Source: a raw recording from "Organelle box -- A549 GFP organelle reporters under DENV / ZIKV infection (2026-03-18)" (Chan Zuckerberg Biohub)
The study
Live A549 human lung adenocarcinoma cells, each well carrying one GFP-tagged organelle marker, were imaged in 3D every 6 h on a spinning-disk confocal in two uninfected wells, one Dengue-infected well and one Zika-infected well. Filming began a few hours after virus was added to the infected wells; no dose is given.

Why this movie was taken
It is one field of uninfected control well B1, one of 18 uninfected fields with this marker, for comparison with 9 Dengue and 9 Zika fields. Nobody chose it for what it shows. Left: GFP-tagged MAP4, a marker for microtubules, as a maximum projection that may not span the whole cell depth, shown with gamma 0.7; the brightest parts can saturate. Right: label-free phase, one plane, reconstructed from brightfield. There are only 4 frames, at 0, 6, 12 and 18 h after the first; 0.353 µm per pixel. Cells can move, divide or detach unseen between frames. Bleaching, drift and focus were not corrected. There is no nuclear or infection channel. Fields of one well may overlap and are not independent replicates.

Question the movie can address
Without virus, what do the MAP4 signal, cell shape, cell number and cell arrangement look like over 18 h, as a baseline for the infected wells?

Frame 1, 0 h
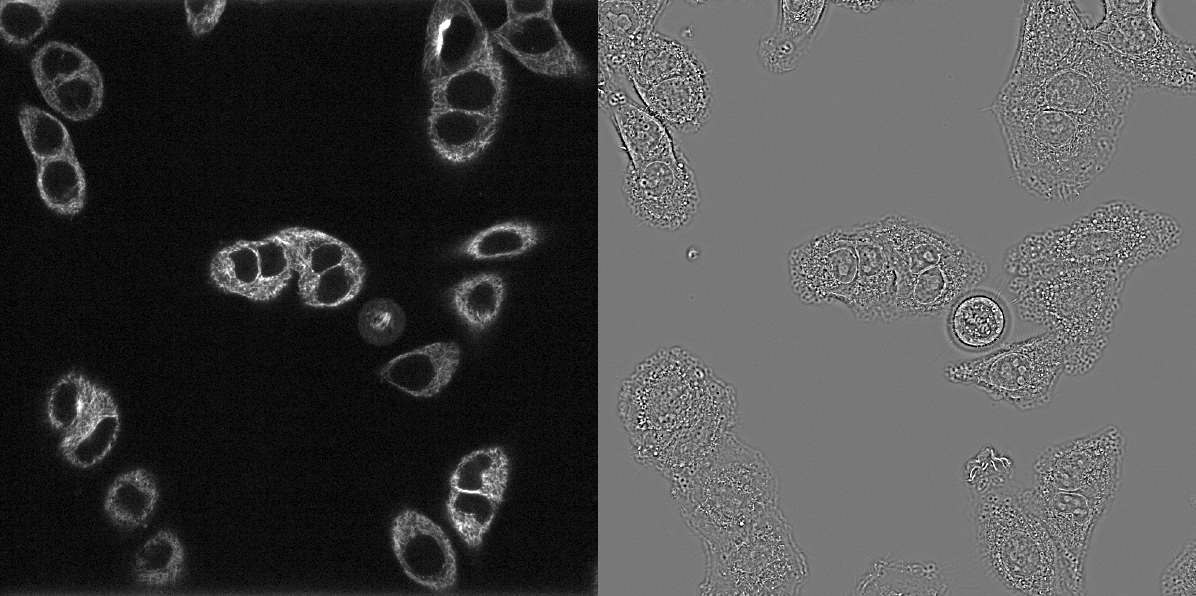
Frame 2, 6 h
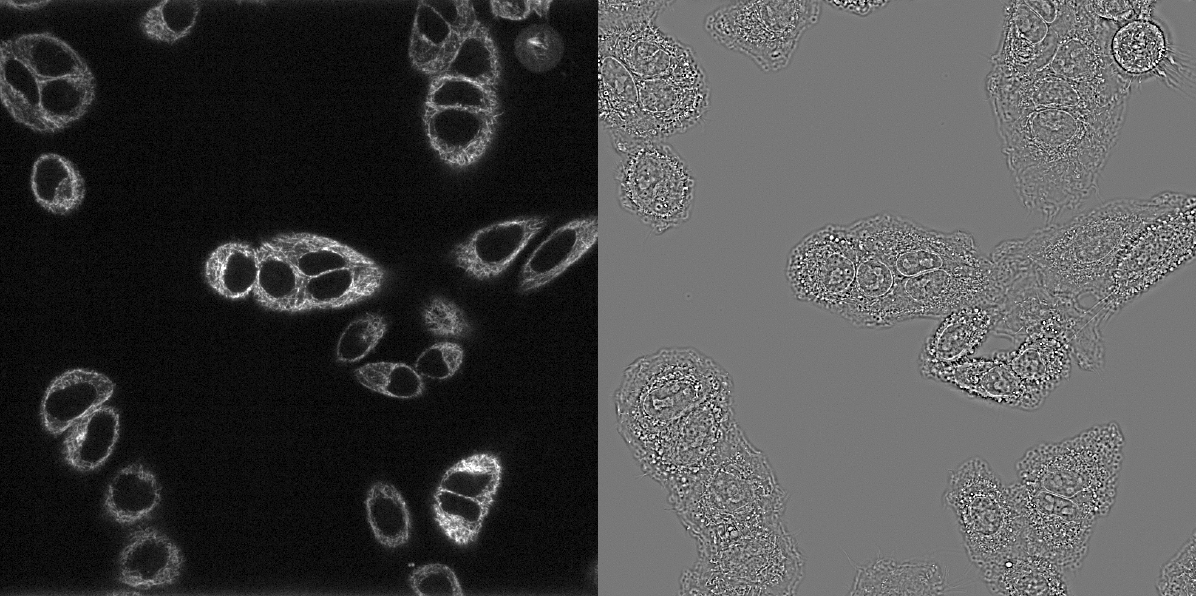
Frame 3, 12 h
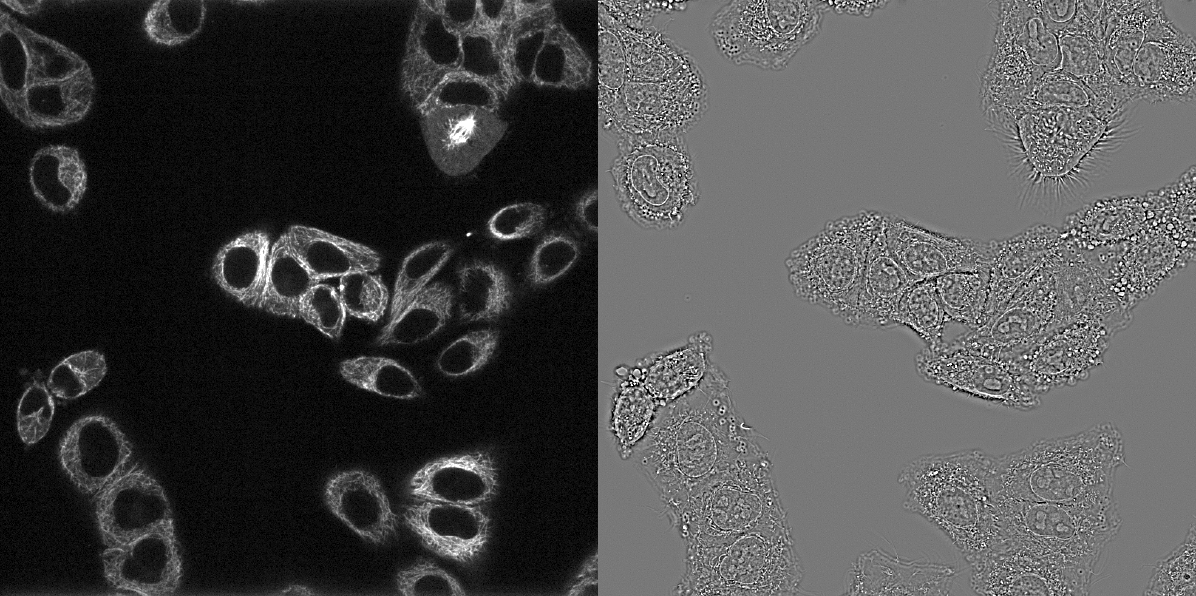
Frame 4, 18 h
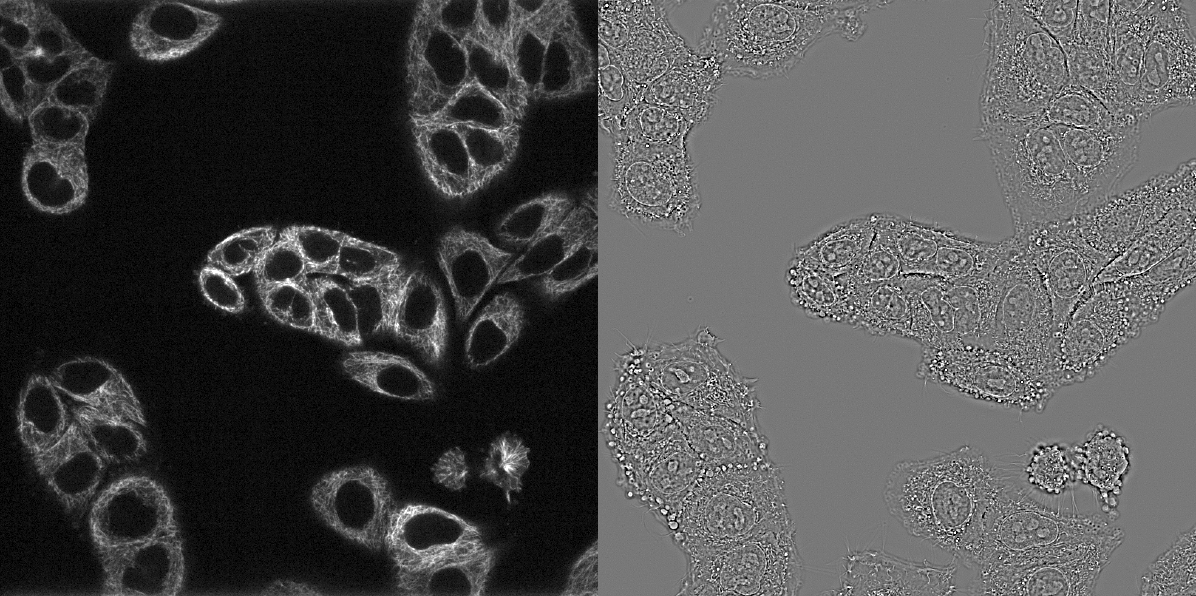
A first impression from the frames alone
Unequal rounded pair with star-like MAP4 fibres and no visible nuclear void. Almost every other interphase cell, including the compact presumed daughters at 6 and 12 h, shows a dark nucleus inside its MAP4 mesh. These two joined bodies (about 13 and 17 µm) show fibres radiating to a serrated edge, with no clear nuclear void and no MAP4-bright midbody bridge. The simplest reading is early G1 sisters still rounded, with the projection catching only their basal microtubules below the nucleus. Unequal cytokinesis, a failing division or early blebbing death would also fit. The site matches the upper bright cell of the 12 h pair, which is no longer seen there. This is the clearest departure from the usual mesh in the field, and it matters because rounding and blebbing could be scored as virus damage in the infected wells.

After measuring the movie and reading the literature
Probably two newly divided cells not yet flattened
In an untreated culture, one pair of small blebby cells in the last picture is probably an ordinary cell division caught before the two daughters flattened, though the division itself was not seen and the cells were not followed afterwards.

This concerns one pair of cells in one frame. Three needed tests cannot be run: the division fell between frames, the movie ends here, and there is no z-stack, DNA or death signal. What follows separates what is seen from what is inferred.

Seen: at 18 h two touching, blebby bodies of 14.0 and 18.9 µm carry radiating MAP4 fibres. Neither has a nuclear void: the largest hole is 0 to 2.9 µm², whereas the same test finds a void of at least 15 µm² in 30-35 of 44 compact objects in six movies. Lack of a void is therefore not unique to the pair. No bright midbody bridge is visible. Retraction fibres still tie the bodies to the surface and neighbours.

Inferred, about 82% likely: these are sisters shortly after an ordinary division. A bright cell present here at 12 h is gone, and by eye the remaining bright nucleus resembles its lower neighbour. Microtubules are organised, unlike the diffuse MAP4 of probable dead fragments in a Zika field. Similar compact pairs occur in 3 of 5 other movies, one each, in untreated and Dengue wells. Of three comparison pairs with a later frame, two are replaced 6 h later by two flat cells with nuclei and one is unresolved.

Several results count against this or do not help. The pair lies 94-97% inside the area covered by cells at 12 h, but 21% of random placements do as well. It holds only 71% of the missing cell's projected MAP4. Its MAP4 area ratio, 1.73, exceeds all four comparison pairs (1.09-1.55), and its intensity ratio, 2.35, exceeds three of four. None of the five other movies shows dense blebs and radiating fibres together. Death (about 9%) and unequal or failing division (about 6%) thus remain open.

The projection may have produced part of the appearance. If it caught mainly basal microtubules, a raised nucleus would leave no void and apparent sizes would depend on flattening; gamma and saturation (17 pixels) also affect brightness. It would not produce the bodies, blebs or retraction fibres, which the separate phase channel shows.

Nearest paper opened is PMC7614879: daughters respread along retraction fibres into their mother's footprint. Beyond that nothing general is new here. No paper accompanies the dataset. The practical point is limited to caution: at least this one uninfected pair could be mistaken for virus damage.

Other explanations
Early blebbing death, with or after division (about 9%). For: dense edge beads, small size, no visible nucleus, unmatched combination in 0 of 5 other movies. Against: organised fibres and attached retraction fibres. Bleb beads also surround small cells with a normal MAP4 ring in uninfected1_0 frame 2; a flattened cell with a void is near that site 6 h later, but its identity is unclear. Not excluded: last frame.
Unequal or failing cytokinesis (about 6%). For: the pair's area ratio of 1.73 exceeds all 4 comparison pairs (1.09-1.55), and its MAP4 sum ratio of 2.35 exceeds 3 of 4 (1.27, 1.43, 1.69; the fourth is 2.88); no visible bridge. Against: projected area and MAP4 depend on flattening and depth, not only volume; one-plane phase ratio is 1.53.
Two unrelated cells that moved in (about 2%). Against: retraction fibres and the missing local cell. Footprint overlap does not decide it (21% by chance).
Imaging artefact (about 1%) for the bodies themselves. Against: visible in both channels, little saturation. The missing void, by contrast, could be produced by the projection.

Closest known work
Nearest opened: PMC7614879 (passages), Ganguli et al. 2023, MCF10A with Ras. Same: daughters respread along retraction fibres into the mother's interphase footprint. Differs: cell line, frequent time-lapse, no MAP4; bleb passages found concerned motility references, not these daughters. What is left as new: nothing general, only a single unfollowed example in A549 with GFP-MAP4.
PMC2198941 (opened in passages): volume of the two daughters recovers before abscission. Same stage; different measurement.
PMC7521479, PMC8490981, PMC544570: search-result openings only, not opened; retraction fibres in mitosis, cortex loss at poles in mitotic exit, cortical contractions in dividing NRK cells.

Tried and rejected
Footprint overlap as a stand-alone test: 94-97% inside, but 21% of random placements match it. Total MAP4 as a lineage or volume test: 71% of the missing cell, neighbour rising. First watershed split of the 12 h pair leaked and was replaced by hand-placed boxes. Size ratio for DENV_7 frame 4 failed (19-fold, seed error), not used. Phase correlation between early frames gave meaningless shifts. In the first void screen a solidity filter dropped the larger body; repeated without it and with one rule for all.

